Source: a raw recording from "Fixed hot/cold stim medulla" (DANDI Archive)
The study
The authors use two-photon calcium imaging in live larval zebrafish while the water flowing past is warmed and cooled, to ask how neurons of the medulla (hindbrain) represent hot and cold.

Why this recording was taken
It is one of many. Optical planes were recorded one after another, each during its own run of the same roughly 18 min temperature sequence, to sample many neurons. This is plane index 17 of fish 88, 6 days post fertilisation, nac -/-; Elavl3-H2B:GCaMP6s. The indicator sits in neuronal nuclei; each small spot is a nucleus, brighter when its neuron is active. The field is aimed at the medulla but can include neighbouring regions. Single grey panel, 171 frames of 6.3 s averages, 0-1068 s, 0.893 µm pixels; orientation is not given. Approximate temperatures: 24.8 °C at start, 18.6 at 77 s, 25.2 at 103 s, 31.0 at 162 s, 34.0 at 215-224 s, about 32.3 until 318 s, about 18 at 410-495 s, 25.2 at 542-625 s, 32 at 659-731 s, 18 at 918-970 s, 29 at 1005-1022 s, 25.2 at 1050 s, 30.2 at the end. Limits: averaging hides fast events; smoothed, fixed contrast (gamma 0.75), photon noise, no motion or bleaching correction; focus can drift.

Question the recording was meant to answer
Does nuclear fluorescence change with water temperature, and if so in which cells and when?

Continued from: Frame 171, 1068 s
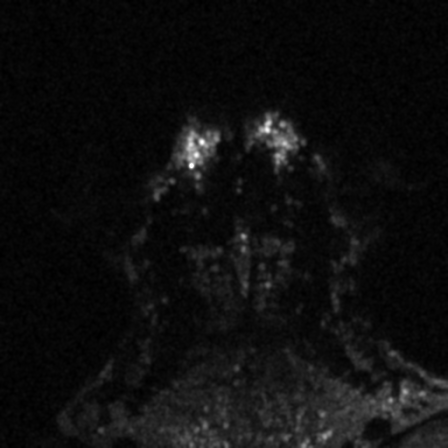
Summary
A larval zebrafish takes on the temperature of its water. In other work, trigeminal neurons relay heat and cold from the skin to hindbrain circuits, which encode temperature or its rate of change. Here nuclear GCaMP6s gives a slow, smoothed record of firing.

Each of the three coolings to about 18 °C raised the signal of the whole field, to about 1.5, 1.9 and 2.1 times its 25 °C level. Lateral nuclei of the broad tissue, both bright groups and a hooked cluster in one lateral band contributed most. Much of the gain was lost while water stayed near 18 °C, from about 430 and 936 s, and the rest on rewarming. Fast warming gave a smaller, brief response: a cluster in one paired patch and medial nuclei of the broad tissue were bright at 207-220 and 647-666 s, then dark while the water stayed hot. A widespread burst at 930 s added to the cold response.

The tissue also moved with temperature. It slid by 2 to 4 µm one way during the fast warmings and by up to about 2 µm the other way during the long coolings, and drifted back when temperature held, so different frames sample somewhat different planes.

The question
Yes for cold across populations; only in part for single cells. The field-wide rise occurred in all three coolings, and also in another plane of this fish and in a second fish. Planes at 69 and 911 s match closely, both near 19 °C during cooling, and their lateral tissue is equally bright. Because the signal fell at constant 18 °C and barely differed between 25 and 32 °C, a direct effect of temperature on the indicator is not the main cause. The hooked cluster is the best single example. It rose to roughly 4 to 5 times its warm level, at 82, 433 and 936 s, fell to about twice that level during both long plateaus, and lost the rest on rewarming. Falling temperature followed by adaptation, with a smaller lasting cold part, fits this.

For heat, the patch cluster is the best candidate. The same cells brightened in both fast warmings to 32 °C or more, and planes with matching surroundings just before or after lack the signal. It follows warming or a linked behaviour, not warmth itself; a first warming to 31 °C did not evoke it, and nuclei at the same place are also bright in the early cold. The midline pair is not shown to be warm-tuned: it brightened at steady 25 °C by 622 s, returned near 26 °C at 1055 s, and one of its nuclei was probably bright in the first cold.

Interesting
1. The brain's movement seems to follow change of temperature more than its level. Thermal expansion of the fish or its mount, or changed muscle tone, could cause this. I am confident of the movement, not its cause. A similar sliding in another plane of this fish argues against chance. Imaging an activity-independent nuclear marker through depth, in live and killed fish, would separate the causes.

2. Cold-associated neurons adapt at different speeds. A row beside the hooked cluster faded by 452 s, and compact cells there by 961 s, each well ahead of the cluster, which kept a lasting part. This could separate cells driven by falling temperature from cells that also report cold. Confidence is moderate, because the order repeated in steady planes. Varying cooling rate and plateau length, with registered volumes, would test it.

3. Brief flares are not tied to one temperature: lateral broad tissue flared at 540-553 s mostly at steady 25 °C, at 930 s in deep cold, and at 1043 s during mild cooling. Swim-linked bursts are a good guess, most secure at 930 s, when the plane held, and least at 1043 s, when it moved. Recording tail movement with a reference marker, across several fish, would test this.

